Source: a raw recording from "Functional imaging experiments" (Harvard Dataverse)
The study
The authors image mushroom body output neurons (MBON03, MBON04 or MBON22) by two-photon microscopy in tethered Drosophila on an air-supported ball, with or without a second, freely moving fly. There are 27 flies, apparently single- or group-housed, each with five 5-min trials.

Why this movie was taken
One of many routine recordings, not chosen for what it shows; it may be uneventful. The head-fixed adult female appears, from its file label, to be single-housed and never given a second fly. This is epoch 2 of 5 (labelled "before"), about 7 min after epoch 1 began; epoch 1 is the control. Neurites of MBON03 (MBON-beta'2mp) are in view. Three panels show one field: top, green, GCaMP6s (calcium); middle, GCaMP6s dF/F, black (0 or less) through purple and orange to pale yellow (1.5 or more), F0 being each pixel's 20th percentile; bottom, magenta, tdTomato (calcium-insensitive structure). Single plane, 0.311 µm/pixel, orientation unknown; 300 frames, 1.00 s apart (0 to 300.6 s), each the mean of 8 raw frames. No timed stimulus; walking not shown. Aligned on tdTomato and smoothed; exposed edges filled by reflection. Focal drift, deformation and bleaching are uncorrected, so changes shared with tdTomato may not be calcium. The authors excluded the first minute, as laser onset appeared to affect fluorescence.

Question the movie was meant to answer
Does calcium signal in MBON03 neurites change over five minutes in a fly alone, and if so when, where, and independently of tdTomato?

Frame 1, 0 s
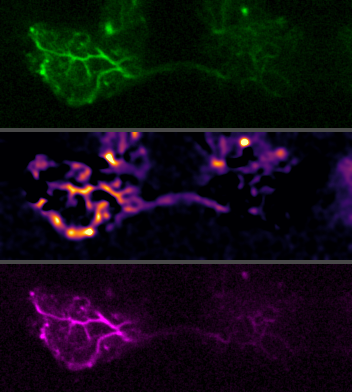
MBON03 is an output neuron of the mushroom body, the fly's associative learning centre. In other work, its dendrites in the β'2m and β'2p compartments collect input from α'/β' Kenyon cells, dopamine neurons modify those synapses, and its glutamatergic output influences approach and avoidance. Each hemisphere has one such cell, whose dendrites fill the opposite β'2mp and whose main axon leaves on that same opposite side [PMC4273437]. Here tdTomato outlines one dense, branched arbor, joined by a thin neurite to a sparser, dimmer one; they are probably the dendrites of the two MBON03 cells, either side of the midline. With no companion and no timed stimulus, the recording probes spontaneous activity, perhaps linked to walking or internal state.

GCaMP6s dF/F is high along the dense arbor's central branches and highest along one margin, and moderate in the connecting neurite, but this pattern may not be calcium. It traces the branches themselves, as it would if they were usually out of focus and gave those pixels a low baseline. The long outermost branch, bright in both dyes yet near zero in dF/F, may simply lie where something bright usually sits. Lower branches of the sparse arbor are near baseline, and a few compact spots in the neighbouring neuropil, possibly boutons or neurites cut across, are strongly raised.

Laser onset, later bleaching or focal drift could also lift the first frame, so later tdTomato must decide.

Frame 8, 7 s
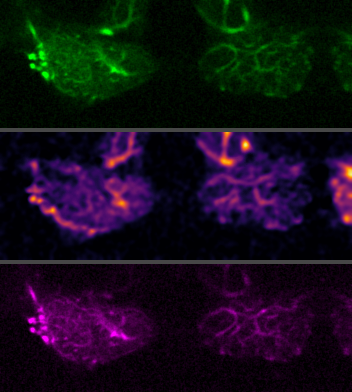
The fly's brain shifts in depth here, so most of the change in pattern is anatomy, not calcium. Between 4 and 7 s tdTomato changes along with GCaMP6s: the thick branches of the dense arbor give way to a fine mesh with a cluster of round profiles at its outer edge (swellings or neurites cut across), and the connecting neurite leaves the plane. The second arbor shows fuller, looping branches, so its earlier sparseness was partly a matter of depth. The cause is probably tissue movement from a posture change, walking or feeding muscles, though slow settling could also do it.

Much of the raised dF/F in the first frame's branches and connecting neurite therefore probably reflects structures that later leave focus, lowering their F0.

One change is not anatomical. From 0 to 1 s GCaMP6s rises by a third to a half in both arbors and in the curved neurites above them, while tdTomato rises only a few per cent. The same one-second jump opens the three other recordings of this fly that were compared, including ones where the plane holds steady, so it is tied to the start of laser scanning rather than to spontaneous MBON03 activity. Whether the cell itself responds to the laser or the indicator does is not shown.

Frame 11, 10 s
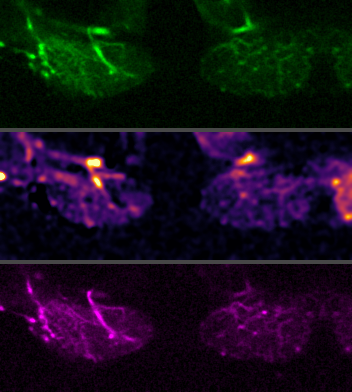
The brain is still moving through the focal plane, and MBON03's two arbors are fading from their start-up brightness rather than showing a new calcium event. Between 7 and 9 s the arbors shift gently, then jump within a second. By 10 s a thick branch of the dense arbor lies lengthwise in the plane, its round marginal profiles have become a beaded chain with a thin outward process, and the second arbor has lost its looping branches. tdTomato shows the same rearrangement, and the abruptness favours a body or muscle movement over slow settling alone.

The dF/F hot spots at 10 s therefore mostly mark neurite entering places that are usually dim, while the dark gap at the margin marks where profiles moved away. The short segment at the branch's tip is strong in GCaMP6s but weak in tdTomato; it was already bright at 7 s, so it probably moved rather than activated.

Under this movement the diffuse signal is falling. From 8 to 10 s GCaMP6s in the second arbor drops by about a tenth while its tdTomato holds steady, and the dense arbor eases slightly. That is too fast for bleaching and fits the elevation that began with laser scanning now decaying.

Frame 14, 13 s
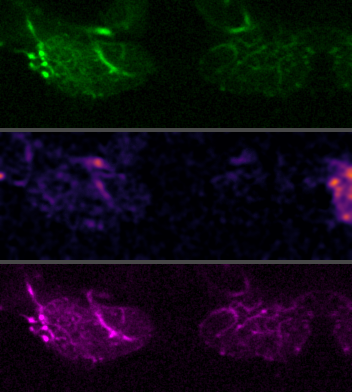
MBON03's calcium signal falls in both arbors here, while the brain also eases back toward an earlier depth. Between 10 and 11 s diffuse GCaMP6s dF/F drops across the second arbor, although tdTomato shows nearly the same branches. By 13 s that arbor is near baseline and the dense arbor only faintly raised, with tdTomato still strong. The fall is too quick for bleaching and fits GCaMP6s clearance, but it is probably the tail of the start-up elevation rather than the end of a spontaneous bout: other recordings of this fly open with the same surge, fading over 10 to 20 s or longer.

Movement complicates the later part. From 12 s, tdTomato shows round marginal profiles regathering beside the dense arbor and a looping branch returning in the second, so the fading hot spots partly reflect neurite leaving focus.

The persistently high patch beyond the second arbor mirrors that arbor's margin and is reflected edge fill, not activity.

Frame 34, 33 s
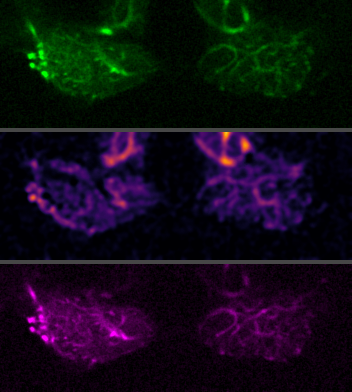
MBON03 shows its first clear calcium rise independent of laser onset: GCaMP6s, low in both arbors at 30 to 31 s, climbs within about 2 s, first in the dense arbor at 32 s and then in the second by 33 s, together with the curved neurites above them. tdTomato keeps nearly the same branches and brightness. So quick and wide a rise suggests a burst of spiking or shared synaptic input. If the arbors belong to the left and right MBON03, common Kenyon-cell drive or a change in behavioural state could recruit both, but walking is not shown, and this is still within the minute the authors excluded.

Before this, the arbors are quiet: the start-up elevation has faded almost to baseline by 16 to 20 s. At 26 s the second arbor rises clearly and fades by 30 s, with little structural change; the dense arbor climbs out of a shallow trough over the same seconds but only weakly, so the two sides respond together at different strengths.

The brain jolts at 18 to 20 s, and focus shifts around 22 s, thinning the thick branch in tdTomato; the raised lower rim of the dense arbor dates from then and is partly movement. The patch beyond the second arbor vanishes from both dyes by 20 s, confirming edge fill.

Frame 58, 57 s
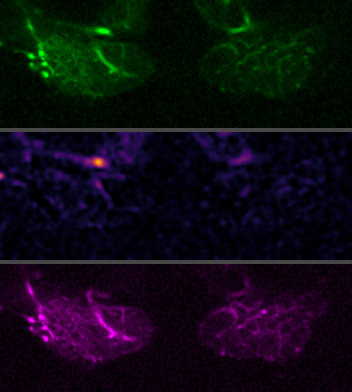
MBON03 activity rises and falls at least twice, apparently on both sides together. GCaMP6s dF/F stays high in both arbors and the curved neurites above them until 37 s, falls by 41 s, recovers at 43 to 46 s and then drifts down, while tdTomato keeps nearly the same branches and brightness. Repeated bouts of spiking or synaptic input probably drive this, and shared Kenyon-cell drive or behavioural state could link the sides. Bleaching cannot explain the recovery. Because the dense arbor's lower rim follows these swings, its signal is not just the movement noted earlier.

From 53 s the brain shifts in depth: in tdTomato, the thick branch lengthens and a hooked neurite appears above it by 57 s. Both arbors are then falling toward baseline although their tdTomato barely changes, so MBON03 is probably going quiet. The curved neurites dim strongly as well, and on the second arbor's side without loss of tdTomato, which points to falling calcium more than lost focus. The short segment above the dense arbor instead brightens at 53 to 56 s. Its faint rise in the tdTomato channel is no more than bleed-through from GCaMP6s, so calcium probably contributes, though the shift may help.

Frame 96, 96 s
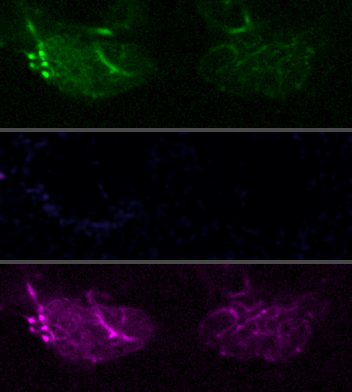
MBON03's calcium rises and falls several times, mostly on both sides but with changing balance, then goes quiet everywhere. tdTomato keeps nearly the same branches and brightness throughout, so most of this is probably calcium. At 63 to 64 s GCaMP6s climbs within about 2 s in the second arbor, and much more weakly in the dense one; by 70 s the curved neurites above the second arbor rise far more than their counterparts on the other side. By 78 to 82 s both arbors and both sets of curved neurites are raised, and by 86 s the arbors are back near baseline. At 88 to 89 s the dense arbor fires a brief burst, gaining about a third within 2 s, most strongly in the part nearest the midline. The second arbor is modest and the curved neurites are silent. By 96 s both arbors are down, too fast for bleaching.

The sides thus usually move together but are not locked. A burst confined to part of one arbor suggests local synaptic input to that dendrite. The curved neurites may be a separate compartment, such as axon, with their own input or calcium handling, or belong to another cell.

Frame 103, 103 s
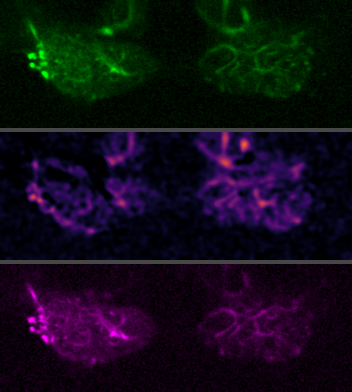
MBON03 becomes active again at the end of this interval, probably on both sides and most strongly in the second arbor. Between 102 and 103 s, GCaMP6s dF/F climbs throughout that arbor and moderately in the dense one, while tdTomato keeps a similar branch pattern and does not brighten. So steep a rise suggests a burst of spiking or synaptic input.

The brain also moves, at 97 s and again by 102 s, into a similar plane where the thick branch is partly lost in tdTomato. The first shift acts as a control: it raises dF/F mainly at the dense arbor's rim and in parts of the curved neurites, without the diffuse rise seen at 103 s. Those two sites are thus movement-sensitive, which weakens my 96 s suggestion that the curved neurites are a separate compartment.

The second arbor also rises weakly at 98 s, after the brain moves back, then fades. Body movement and MBON03 activity may be linked, but two instances cannot show it.

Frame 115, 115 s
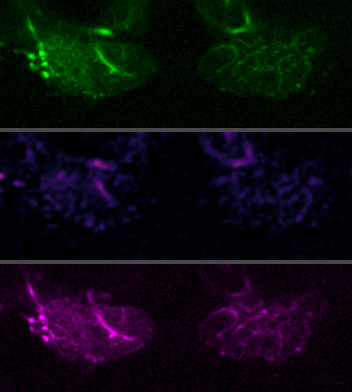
MBON03's burst involves both arbors but is weighted to the second, and its calcium lasts longest in the curved neurites. The second arbor holds high GCaMP6s dF/F through 107 s, falls by half by 109 s and, after a slight rebound, keeps only about a fifth of its rise at 113 s. tdTomato keeps similar branches and brightness, so spiking or synaptic input probably subsided and calcium was cleared. The dense arbor rises at the same moment and stays modestly and evenly raised from 105 to 113 s. The second arbor's swings are usually about one and a half times the dense arbor's in this fly, but here they are two to three times as large, so any shared drive reached the two sides unequally.

The curved neurites above the second arbor peak at about 105 s and still keep more than half of their rise at 113 s. Their tdTomato stays steady. This partly restores my 96 s suggestion of separate calcium handling or local input, though another cell remains possible.

By 115 s both arbors are lower and the curved neurites dimmer, but the brain has shifted: tdTomato shows the long thick branch and hooked neurite seen at 57 s. The final drop is therefore less certain, and the warm spot on that branch is probably repositioned neurite.

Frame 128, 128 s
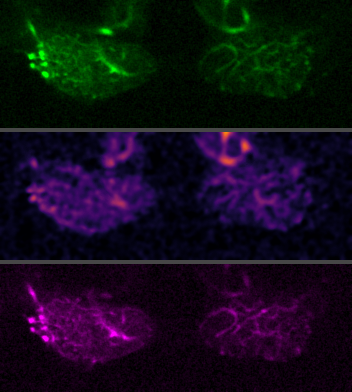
MBON03 goes quiet in the dense arbor alone, then becomes active in both arbors at once. By 119 s the brain is moving back from its shifted position, with the long branch shortening in tdTomato, yet GCaMP6s in the dense arbor is near baseline, so the fall that began at 115 s was probably real there. The second arbor is not quiet: it stays modestly raised at 117 to 118 s while the dense one is dark, one of the clearer separations of the sides. The dense arbor then rises by 121 s and fades by 126 s. Within the next 2 s calcium climbs throughout both arbors by a similar amount, while tdTomato stays similar. A burst of spiking or shared synaptic input would explain this.

The curved neurites follow a different course: they rise on both sides between 119 and 121 s and stay high at 126 s, when both arbors are low. This favours separate calcium handling, local input or another cell, though their changed outline in GCaMP6s means movement may contribute. The dense arbor's rim and thick branch also stay warm at 126 s, probably repositioned neurite.

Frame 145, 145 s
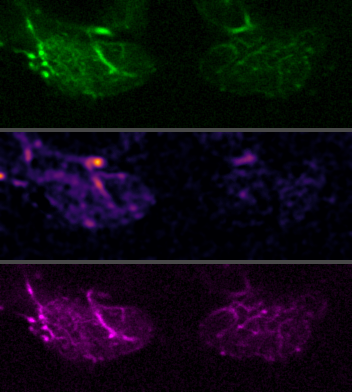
MBON03 activity wanes together in both arbors, then surges in the dense arbor alone. Through 137 s tdTomato keeps nearly the same branches, so the swings are probably calcium: both arbors stay raised to 131 s, the second briefly strengthens at 133 to 135 s as the dense one declines, both are lowest at 138 s, and both recover slightly at 140 s. The curved neurites above the second arbor stay bright at 137 s as the arbors fade, again suggesting slower or separate calcium handling.

At 142 to 143 s calcium doubles its elevation throughout the dense arbor while the second keeps falling, the most one-sided event so far. The brain is shifting too, since tdTomato shows the thick branch lengthening and the hooked neurite by 145 s. Yet the dense arbor's tdTomato does not rise beyond bleed-through, and a similar position at 57 s showed a quiet arbor, so position alone is an unlikely cause. The two sides probably belong to two cells that can receive partly separate input; in other work MBON03 dendrites receive synapses from MBON11 as well as Kenyon cells [PMC7909955]. By 145 s the dense arbor has partly declined and the second is near baseline. The hot spots on the hooked neurite and thick branch are partly repositioned neurite, but they fade with the arbor, so calcium probably contributes.

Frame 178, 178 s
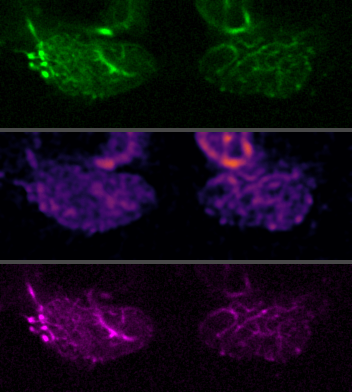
MBON03 goes through its longest quiet stretch seen so far, then becomes active on both sides together. By 151 s the dense arbor has finished its steep decline, and GCaMP6s in both arbors keeps sinking slowly through 173 s. tdTomato still shows the branches, so calcium is low rather than the neurites lost; these frames probably help set F0, so "baseline" means low calcium, not none.

From 174 s calcium climbs evenly through both arbors in the same second, most of it within 2 to 3 s, and peaks near 178 s while tdTomato keeps nearly the same branches and brightness. A burst of spiking or shared synaptic input, perhaps tied to behavioural state, would explain this. Movement would not: the shift at 156 s warms only marginal profiles and scattered neurites, and the arbors were dark at 161 to 163 s in practically the position they hold at 178 s.

The curved neurites rise most, especially above the second arbor, but here they join the arbors rather than clearly outlasting them, so they probably share the drive even if their calcium handling differs.

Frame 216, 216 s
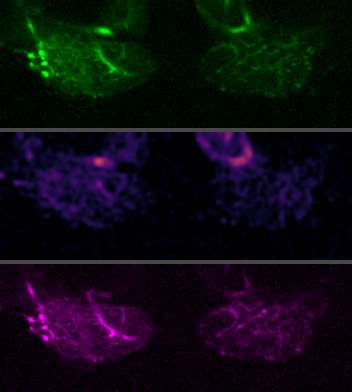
MBON03's two-sided activity dips at 181 to 182 s, peaks again at 184 to 185 s, and then fades in steps with a further two-sided bout at 197 to 199 s. At 184 s GCaMP6s is higher throughout both arbors than at 178 s; half of it is gone within about 2 s, probably because spiking or synaptic input stopped and calcium was cleared. tdTomato shows the thick branch shortening by 191 s, so movement complicates the later part of this fall. The arbors are lowest at 193 to 195 s, then rise again diffusely at 197 to 199 s, reaching nearly their 178 s level in the dense arbor, and fall by 201 s.

At 203 to 207 s the second arbor is modestly raised while the dense one stays low. Both are low at 211 s, and by 216 s the dense arbor rises faintly.

The curved neurites stay high throughout, including at 193 to 195 s when the arbors are at their lowest, so they outlast them even though they share the onset of the burst. From 203 s the hooked neurite returns in tdTomato, so the remaining spots on the thick branch and curved neurites may be partly positional.

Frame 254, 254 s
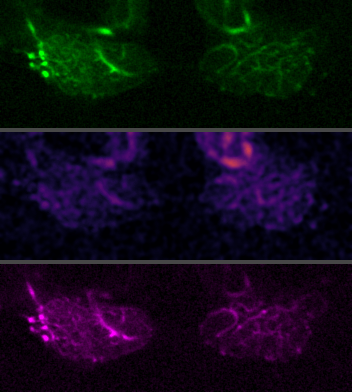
MBON03 is active in both arbors for most of this interval, after a start led by the dense one. At 222 to 223 s GCaMP6s rises in the dense arbor while the second is near baseline; both dip at 225 s during a focus shift, then both climb from 227 s. The second arbor peaks at 235 s and the dense one at 237 s, both ease by 240 s, and smaller shared rises follow at 243 and 249 to 252 s. The second arbor's swings are the larger, but by about the ratio usual in this fly, so spiking or synaptic input probably rises and falls on both sides under a common drive. The 227 s onset is less certain, because tdTomato shows the long thick branch and hooked neurite at 222 s and a shifted plane by 229 s, so the sharp branch-shaped streaks may be partly neurite entering focus. The empty background also rises slightly in dF/F, so weak diffuse signal should be read cautiously.

The curved neurites above the second arbor fade to 240 s and brighten strongly again at 243 and 249 s. Both rises coincide with modest arbor rises, but between them the curved neurites stay bright while the arbors sag at 247 s. That fits shared drive with slower or larger calcium signals, or another cell driven alongside.

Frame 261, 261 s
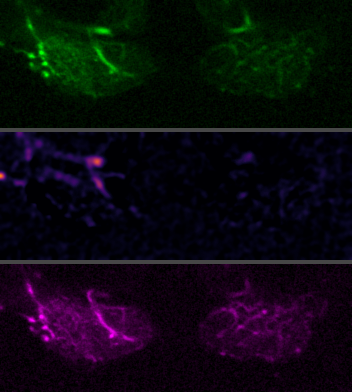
MBON03 falls quiet in both arbors here, ending the long two-sided activity. Until 257 s GCaMP6s is moderate on both sides, easing slowly in the second arbor and holding in the dense one; the differences between them are too small to count as separate events. From 258 s both arbors drop to near baseline within about 4 s. By 259 s the brain has shifted, with tdTomato showing the long branch and hooked neurite again, but the arbors' tdTomato dims by only a few per cent, so most of the fall is probably calcium being cleared after spiking or synaptic input stops. The remaining hot spots on the hooked neurite and thick branch, and at the field edge, are probably repositioned neurite.

The curved neurites above the second arbor begin dimming at 257 s, slightly before the arbors' steep fall, and have nearly disappeared by 260 s. Their outline narrows in GCaMP6s, so loss of focus may contribute, but their tdTomato stays steady and a real calcium fall is likely. Here they do not outlast the arbors.

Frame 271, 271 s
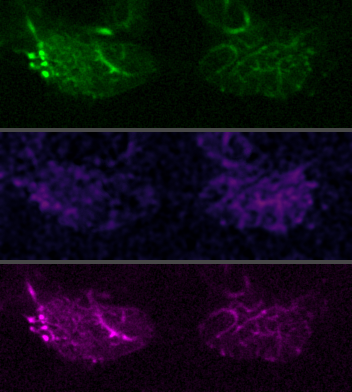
MBON03 sinks into a second deep quiet, nearly as low as the one before 174 s, then becomes active on both sides within about 2 s. By 266 s GCaMP6s dF/F in both arbors falls to zero or below, darker than the surrounding background, and stays there through 269 s. tdTomato still shows the branches, so spiking or synaptic input was probably minimal and residual calcium cleared, although late bleaching could deepen the low. Small movements make the hot spots on the hooked neurite vanish, return faintly and fade again while the arbors stay dark, which suggests that those spots are positional.

Between 269 and 271 s calcium climbs diffusely throughout both arbors. The second rises by nearly twice as much as the dense one, close to the ratio usual in this fly, so a single shared drive could explain it. The brain also shifts, with the hooked neurite fading and the thick branch shortening in tdTomato, but tdTomato in the arbors recovers by only a few per cent, so movement alone is an unlikely cause. The curved neurites above the second arbor reappear at the same time, with steady tdTomato.

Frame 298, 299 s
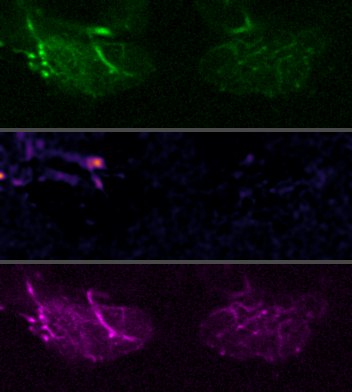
MBON03 completes the burst begun at 271 s, then a local event in the neurites above the arbors precedes one last, smaller two-sided bout. By 275 s GCaMP6s climbs through both arbors, more strongly in the second, while tdTomato stays similar, supporting spiking or shared synaptic input. Both arbors are near baseline by 281 s. The thick branch lengthens there, but the arbors remain low at 286 s after it shortens again, so the decline was probably real. They rise again from 287 s, peak at 291 s and ease by 294 s.

The short segment above the dense arbor leads this last bout. Between 281 and 284 s its GCaMP6s roughly doubles, with the adjoining curved neurites, while both arbors are still at baseline; it stays intense until about 295 s. The curved neurites above the second arbor follow more gradually. The tdTomato channel brightens at the segment too, but only by as much as bleed-through from so bright a GCaMP6s signal would give. This favours local input or separate calcium handling, as in an axon, or another cell, though slight refocusing remains possible.

By 299 s both arbors are at or below baseline, but the hooked neurite has returned, so movement or bleaching may deepen this final quiet.

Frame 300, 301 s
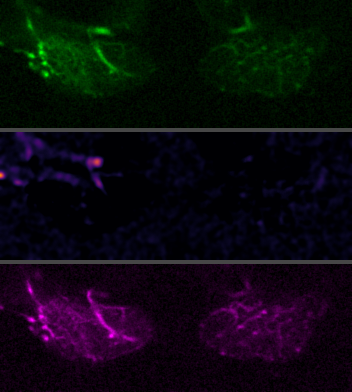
MBON03 ends the recording quiet on both sides. GCaMP6s dF/F stays at or below baseline in both arbors from 299 to 301 s, while tdTomato keeps nearly the same branches. With the brain now holding still, movement during these seconds does not explain the low signal, though the shifted plane and late bleaching may still deepen it. The short segment above the dense arbor remains the strongest spot, but its GCaMP6s is still falling, by about a sixth in these 2 s, continuing a smooth decline since about 295 s. That fits calcium clearance, though the shifted plane may contribute.

Over the five minutes, this lone fly's MBON03 probably did change its calcium without a timed stimulus, in bouts lasting seconds that usually involved both arbors together, larger in the second, and were occasionally confined to one. The best evidence is diffuse rises with stable tdTomato, as at 33, 103 and 174 to 178 s. Shared Kenyon-cell drive or behavioural state may explain them, but without walking data the cause stays open, as does whether the curved neurites belong to MBON03.

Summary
MBON03 reads out the mushroom body: in other work, its β'2 dendrites collect α'/β' Kenyon-cell input that dopamine can modify, and its glutamatergic output biases approach or avoidance. Each hemisphere has one, with dendrites in the opposite β'2mp [PMC4273437], so the two arbors here are probably two cells. In this lone fly both showed calcium bouts lasting seconds against a quieter background. The first 15 s combined brain movement with a GCaMP6s surge that also opens this fly's other recordings compared, so it belongs to laser onset. Both arbors then rose at 32–33, 43–46, 78–82, 103 and 128 s. The longest quiet stretch (151–173 s) ended in a two-sided burst peaking at 178 and 184–185 s, with another bout at 197–199 s. Sustained two-sided activity from 227 to 257 s gave way to a second deep quiet (265–269 s), then bouts at 271–278 and 287–293 s, and both ended quiet. Bursts of spiking or shared synaptic input, followed by calcium clearance, would explain these bouts. Repeated depth shifts added local hot spots.

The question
Yes, with limits. Calcium very probably changed without a companion or timed stimulus, and independently of tdTomato: once GCaMP6s bleed-through is allowed for, tdTomato in the arbors barely moves during bouts, and frames in practically the same position (162 and 178 s) differ by a rise of roughly four fifths in the dense arbor and more than double in the second. The clearest arbor-wide rises came at 31–33, 101–104, 126–128, 174–178 and 269–271 s; the first falls in the minute the authors excluded. Both arbors moved together (correlation 0.87, no lag at 1 s sampling), the second by about one and a half times as much. The 0–10 s pattern is mostly anatomical, and the 227 s onset and the lows near 115 and 301 s are partly confounded by movement. tdTomato fell by about a tenth in the dense arbor over the recording, so late lows may include bleaching. One fly in a single plane, without walking data, cannot show the cause or whether being alone matters.

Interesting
1. The arbors usually share their bouts but occasionally part: the dense one alone at 88–89 and 142–143 s, the second alone at 117–118 s. This could reflect unequal input to two cells, or local dendritic input, since the 88 s burst was strongest nearest the midline. Moderately sure; label single cells and image both sides volumetrically.

2. The curved neurites can outlast the arbors (113, 126, 193–195 s), and the short segment beside them brightened at 283 s, about 4 s before the arbors. They are bright in GCaMP6s but faint in tdTomato. They could be an axonal compartment with its own input or calcium handling, or another cell. Moderate to low confidence, since tdTomato is a weak control there; trace them and image in volume.

3. The brain returns repeatedly to a similar shifted position, often when the arbors are quiet (59, 161, 261, 301 s), and some bouts begin near shifts (103, 271 s), although others do not (33, 128 s). Posture or muscle movement could accompany MBON03 activity through behavioural state. Low confidence; synchronise imaging with leg and proboscis video, and repeat with calcium-insensitive GFP.

